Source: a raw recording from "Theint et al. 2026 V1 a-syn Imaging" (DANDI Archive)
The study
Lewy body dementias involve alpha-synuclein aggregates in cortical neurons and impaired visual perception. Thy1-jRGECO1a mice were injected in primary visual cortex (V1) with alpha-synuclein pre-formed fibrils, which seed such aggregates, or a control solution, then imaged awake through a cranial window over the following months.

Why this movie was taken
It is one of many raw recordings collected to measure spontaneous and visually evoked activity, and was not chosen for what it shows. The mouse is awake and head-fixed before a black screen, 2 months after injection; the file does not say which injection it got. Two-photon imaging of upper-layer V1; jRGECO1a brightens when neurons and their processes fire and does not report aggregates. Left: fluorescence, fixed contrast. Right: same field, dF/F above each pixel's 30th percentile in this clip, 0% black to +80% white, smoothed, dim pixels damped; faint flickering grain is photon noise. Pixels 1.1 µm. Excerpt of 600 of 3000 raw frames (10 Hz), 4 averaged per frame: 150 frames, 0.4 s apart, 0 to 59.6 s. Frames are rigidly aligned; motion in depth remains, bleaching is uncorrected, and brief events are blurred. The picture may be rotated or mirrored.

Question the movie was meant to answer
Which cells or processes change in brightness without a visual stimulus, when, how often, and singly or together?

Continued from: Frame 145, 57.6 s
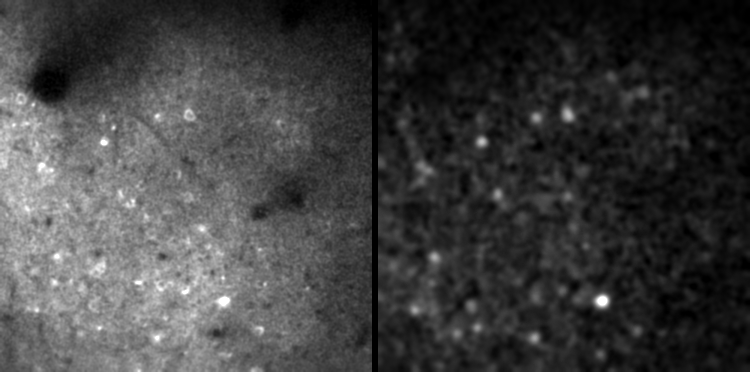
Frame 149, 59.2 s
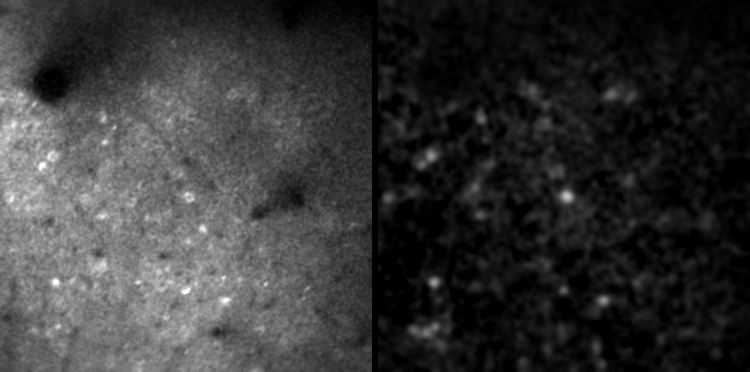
The network reaches another broad, shared peak and then lets go, leaving a few neurons whose calcium falls at different rates. At 58.4 s the neuropil is about 14% above its usual level, its highest of the minute, and about sixteen somata are raised. The recurrent lower neuron stays at or near the display ceiling through 58.8 s and has dimmed clearly by 59.2 s. Continued spiking followed by calcium clearance explains that course, and a neighbour about 45 µm away fades alongside it. The soma below the large vessel gap also declines over several samples, as after repeated spikes.

Within the next 0.4 s the neuropil drops by about 9%. The upper member of the lower pair, which peaks at 58.4 s, falls in the same step while its partner becomes brighter. Clearance can be that fast with this sensor, and the two have already fired together and apart, so a true handover is plausible. The steady puncta lose contrast again by 59.2 s, so tissue movement may still exaggerate it.

At 59.2 s one mid-field neuron brightens as a crisp ring while most tissue is quieter. It was weakly raised there at 57.6 s, so a small burst or refocusing could explain it.

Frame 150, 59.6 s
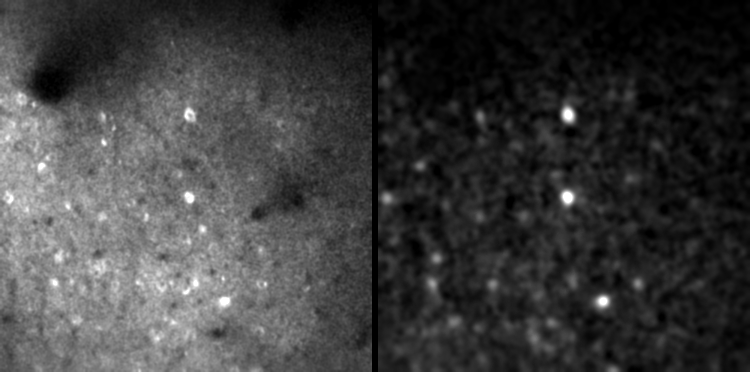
Three widely separated neurons now burst within the same 0.4 s step, much more strongly than about ten weaker cells and a modest neuropil rise around them, so the clip ends in selective but coincident firing. The mid-field cell goes from a crisp ring to a brightly filled soma in the same place. This strengthens the case for a real burst over the refocusing I allowed at 59.2 s. A lower neuron about 120 µm away, the recurrent one, was already weakly raised and also reaches the display ceiling, as calcium entry during several spikes would produce.

The third cell, roughly 90 µm from the mid-field one on its upper side, was near baseline at 59.2 s and is now a bright ring. It is one of the two upper cells raised at 57.2–57.6 s and the neuron that burst at 22.0 s, so firing explains its strength better than a move into focus.

Shared input could recruit all three, though one coincidence cannot exclude chance. Weaker spots come and go as the fine tissue texture changes, including a lower cluster that vanishes, and the steady puncta are still reduced in contrast, so movement in depth probably accounts for some of those.

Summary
Pyramidal neurons in awake V1 fire on recurrent, thalamic and arousal-linked input. Each burst admits calcium, which jRGECO1a reports as a transient that can halve within 0.1–0.2 s in such mice (PMC6181368). Here activity was mostly sparse and kept changing membership. Solitary bursts and repeat firing dominated the first 15 s, followed by a loosely staggered episode at 16.8–17.2 s. About twenty somata brightened together at 26.0 s, opening nearly 5 s of broad activity with rapid turnover, in which a vessel-side neuron discharged strongly at 26.8–27.6 s. Another broad recruitment at 52.4–52.8 s and a series at 56.0–58.4 s followed, and three separated neurons fired together at 59.6 s. Neuropil and most somata fell together at 30.8–34.4 s (with a brief return at 33.2 s), 40.4–40.8 s and 53.2–54.0 s. In these lulls the diffuse signal sank 12–15% below its usual level almost evenly while steady puncta kept their contrast, which argues against dimmer light or tissue movement. Tissue movement is clear only at 26.0–30.4 s and 56.4–59.6 s, when those puncta lost contrast.

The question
Partly answered. Somata account for the clearest changes, singly (16.4, 35.6, 49.6 s), in small sets (36.8, 59.6 s) or in groups of ten to twenty or more (26.0–30.4, 52.4, 56.0–58.4 s). Neuropil rises and falls with the number of active somata, and fine processes, probably dendrites, brighten at 26.8 s. Of about 120 active sites, roughly 70% brightened one to three times in the minute. A lower neuron did so about a dozen times, from 0.0 to 59.6 s, but was silent from about 31 to 45 s. Partners do not fire in lockstep, as the opening pair and the mid-field pair of 36.8 s show. Exact rates and synchrony within 0.4 s remain open, and depth motion can mimic weak onsets and losses in the two movement periods. Nothing here shows an alpha-synuclein effect.

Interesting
1. The lower neuron fires about a dozen times, in clusters separated by a long silence, while many cells appear once. This could reflect a skewed firing distribution, as in other cortex, or pathological hyperactivity. I am confident that it recurs, not why. Count motion-corrected events per cell over the full recording, compare fibril- and control-injected mice, and stain the same cells for phosphorylated alpha-synuclein.

2. Broad activity coincides with tissue displacement at 26.0–30.4 and 56.4–59.6 s, and the first period ends in an abrupt lull as the puncta recover. The animal may have moved, with arousal driving the network; yet V1 excitatory cells of other mice barely responded to locomotion in darkness (PMC5030095), and the 52.4 s recruitment came without clear displacement. I am fairly sure of the lulls and of the displacement, unsure of the link. Record pupil and locomotion, and image several planes with an activity-independent fluorophore.

3. The vessel-side neuron's discharge lights fine curved processes above and below it while the network is broadly active. It bursts again at 30.4 s. Back-propagating spikes or a dendritic calcium event could do this. The strong burst is likely, but that the processes belong to this cell is a guess. Sparse labelling with fast volumetric imaging, or a patch recording from the soma, would test it.

